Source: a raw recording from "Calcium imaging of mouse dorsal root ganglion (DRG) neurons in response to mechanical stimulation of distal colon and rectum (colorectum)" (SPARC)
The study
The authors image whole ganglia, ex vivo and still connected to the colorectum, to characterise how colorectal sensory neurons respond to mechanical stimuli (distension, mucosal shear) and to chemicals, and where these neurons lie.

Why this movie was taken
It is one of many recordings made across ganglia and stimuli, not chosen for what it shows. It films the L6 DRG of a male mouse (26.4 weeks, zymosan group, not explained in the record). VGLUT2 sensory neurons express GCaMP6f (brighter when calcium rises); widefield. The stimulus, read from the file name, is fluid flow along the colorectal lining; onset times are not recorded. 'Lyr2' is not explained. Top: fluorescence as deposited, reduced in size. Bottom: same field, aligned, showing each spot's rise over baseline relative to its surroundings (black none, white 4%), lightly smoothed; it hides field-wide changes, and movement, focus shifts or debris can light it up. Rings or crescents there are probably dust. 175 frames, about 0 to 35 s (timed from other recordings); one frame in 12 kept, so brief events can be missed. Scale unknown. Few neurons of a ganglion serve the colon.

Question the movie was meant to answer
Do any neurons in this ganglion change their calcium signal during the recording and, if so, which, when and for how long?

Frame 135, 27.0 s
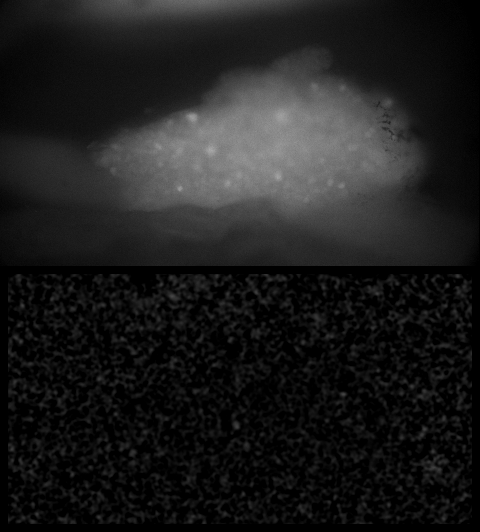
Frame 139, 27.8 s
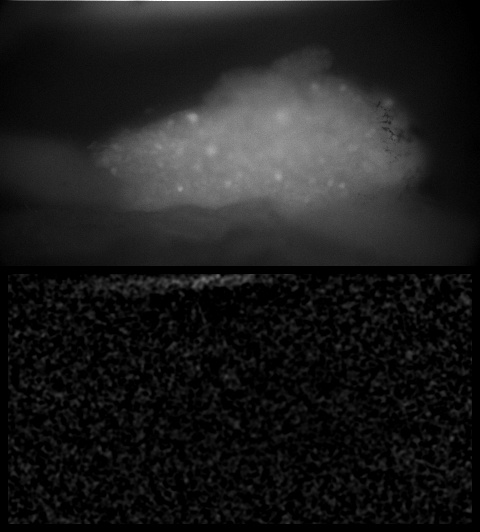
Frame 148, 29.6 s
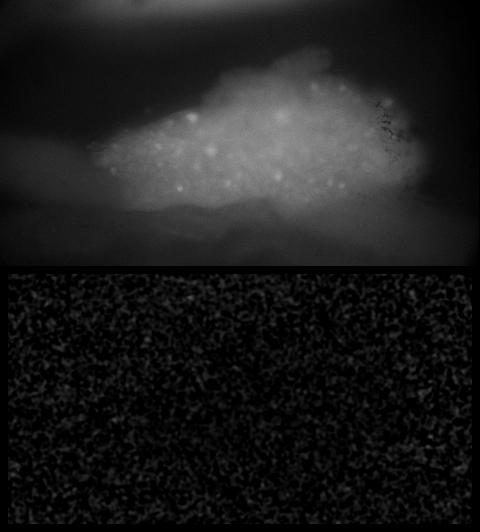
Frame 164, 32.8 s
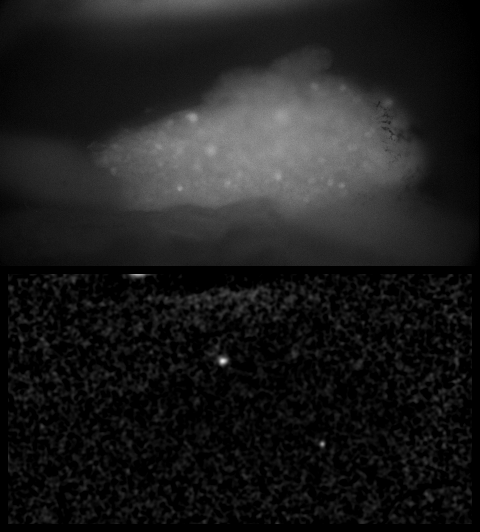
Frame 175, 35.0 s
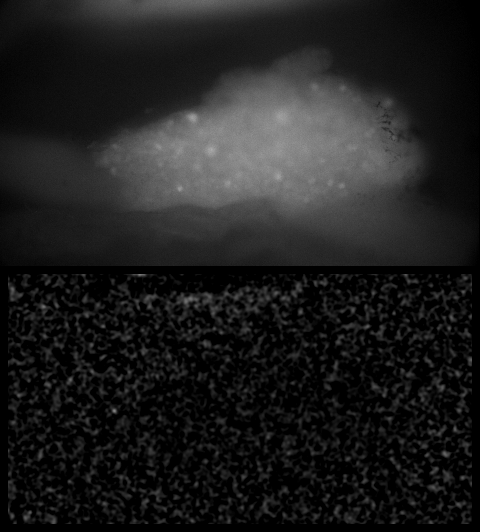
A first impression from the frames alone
Largest sustained response starts as the tissue returns to its starting position and ends just after the jostling stops. Seen: the soma is dark through 30.0 s, clear at 31.0 s, beyond the map scale at 32.0 s, and gone by 34.0 s. The neighbouring tissue's border shows a compact edge signal in the early still frames, mostly a broad band from about 11.5 s, and the compact form again by 32.0 s, so the preparation moves back while this cell loads calcium. The notes place the end of jostling near 32.6 s and the start of the cell's decline at 32.8 to 33.2 s, within about 0.2 to 0.6 s. Notes and summary treat this cell as unlinked to the stimulus, but its timing fits a late, ramped or offset-type drive as well as chance. Inference: an afferent that responds when flow falls, the gut recoils or the nerve relaxes would look like this. It is one episode with no recorded flow time, so coincidence remains quite possible.

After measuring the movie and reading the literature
Nerve cell bursts outside the flow period too
One sensory nerve cell lights up near the end of this recording, but in both other flow recordings where it can be seen it also bursts before the tissue visibly moves, so it is more likely firing on its own than answering the end of flow.

Two tests that the proposed off-response needs cannot be run: there are no valve times and no stimulus-free recordings. The test that can be run goes against it. A late burst recurs in 1 of 2 other flow movies where the cell is seen, and in 2 of 2 the cell also bursts before the tissue visibly moves.

The event itself is real. A soma at the upper margin brightens from 30.2 to 33.8 s by about 6%. Its surround stays flat, and its height is the same in both frame positions. One frame in 12 was kept, so single spikes are lost, but a burst spanning about 18 kept frames and recurring at one soma in five movies is not made by sampling, averaging or alignment. It is only marginally the largest event, and another cell has the larger total signal.

The 'jostling' to 32.6 s is a different matter. From about 29.4 s the image flips between two exact poses, with optical shading and tissue moving together. The paper registers its stacks, so I infer a processing effect. The border signal is mostly one edge row, and residual sideways position does not return to its early value.

Across six movies of this ganglion, the cell makes 8 bursts in 5. They start at 2.4 s in two flow movies, near 30 s in two, and at varying times in two distension movies. The best account is ongoing activity (about 72%). Its origin in the gut, and its nature as spike trains, are untested.

Evidence against plain chance should be stated. None of the 5 flow-movie bursts starts between 8 and 29.5 s; the pooled shift test gives p 0.003, but single movies give 0.28, 0.12 and 0.03, and the window was chosen after looking. Noise is not higher inside it, and other active cells do not share the pattern. In both distension movies a burst begins within about 1.2 s of the second visible step, before it in one and after it in the other; control positions there also cross threshold more often, so these bursts are less secure. Silence in Lyr0_3s is probably focal plane. Suppression by flow remains a lead for one neuron (about 13%), an off-response less likely (about 7%).

The source paper, in the parts read, covers evoked classes only. The nearest precedent is spontaneous firing of afferents in colitic rats, inhibited by light skin contact; spontaneous DRG calcium activity in inflammation is also known. The record does not explain 'zymosan group', so no link to inflammation is claimed. Full-rate files with valve times and minutes of unstimulated recording would decide.

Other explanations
1) Ongoing activity suppressed during flow, about 13%. For: 0 of 5 bursts start in the 8-29.5 s period; mean signal inside minus outside -1.22%, circular-shift p 0.003 for the three movies together. Against: window chosen after seeing the traces and p varies 0.0006-0.012 with window; movie by movie p is 0.28, 0.12 and 0.03; the two distension movies together show no such effect (p 0.23), which would fit flow-specificity but also low power; no resumption for about 4-5 s in Lyr1_4s.
2) Off-response to flow ending or recoil (first reader), about 7%. For: main and Lyr1_1s start at 30.2 and 30.4 s, close to each other. Against: Lyr1_4s has none after motion stops at about 29.5 s; two movies burst before motion; in Lyr1_1s the burst begins before the last edge movement at about 30.8 s.
3) Drive by stimulus in a way not recognised (early unlogged flow, distension steps, ramp), about 6%. For: second-step coincidence above. Against: burst precedes the step in one movie and follows it in the other; later bursts differ.
4) Movement, focus or processing artefact, about 2%. Against: pose-independent height, flat surround, recurrence at one soma. Control hits are commoner in distension movies (39 and 50 of 653), so those bursts are less secure than those in flow movies (3-15 of 653).

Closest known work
Nearest: PMC7811974 (opened, keyword passages). Rats with TNBS colitis: spontaneous firing (mean 0.33 Hz) in colitis rats and none in normal rats; a Q-tip on the skin field inhibits it at once, with instant recovery. Same: ongoing lumbosacral afferent activity, inhibited by gentle contact. Differs: rat, in vivo, skin contact, spikes. Left as new: only the possible silence during luminal flow, in one neuron and three movies, untested.
PMC11017743 (opened, passages): spontaneous calcium transients in mouse L4 DRG in inflammatory pain, silenced by lidocaine on the nerve. Differs: in vivo, paw or joint, no flow.
PMC6513768 (opened, passages and Results): same kind of colorectal GCaMP6f preparation; evoked classes; no off-response or flow suppression in parts read.
PMC12140901 (abstract only): clustered spontaneous firing after nerve injury.

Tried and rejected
Movement artefact: rejected. Off-response: 1 of 2 repeats, 2 of 2 pre-motion bursts. Flow suppression as a main claim: not adopted, since single-movie p values are 0.28, 0.12, 0.03 and the window is post hoc. Is silence just a period of worse noise? No: noise inside the window is 0.35-0.51%, against 0.43-0.61% outside, in the three movies. Do other active cells also avoid the window? No general effect: out-preferring active ROIs 1 of 3, 3 of 7, 0 of 1, 1 of 2 in main, Lyr1_4s, Lyr1_1s, Lyr0_3s; neighbouring ROIs can share a source. Non-rigid motion timing showed distension steps but was too weak for flow timing. An earlier stricter threshold missed the 14-16.4 s burst in Lyr1_3d. Local shift fits in dim areas are noisy. Lyr0_3s silence is not counted as a negative: its image matches the main field least well (r 0.88), probably another focal plane. Lyr0_2d, S1 and L5 movies not opened. First alignment script failed, rerun as a check.

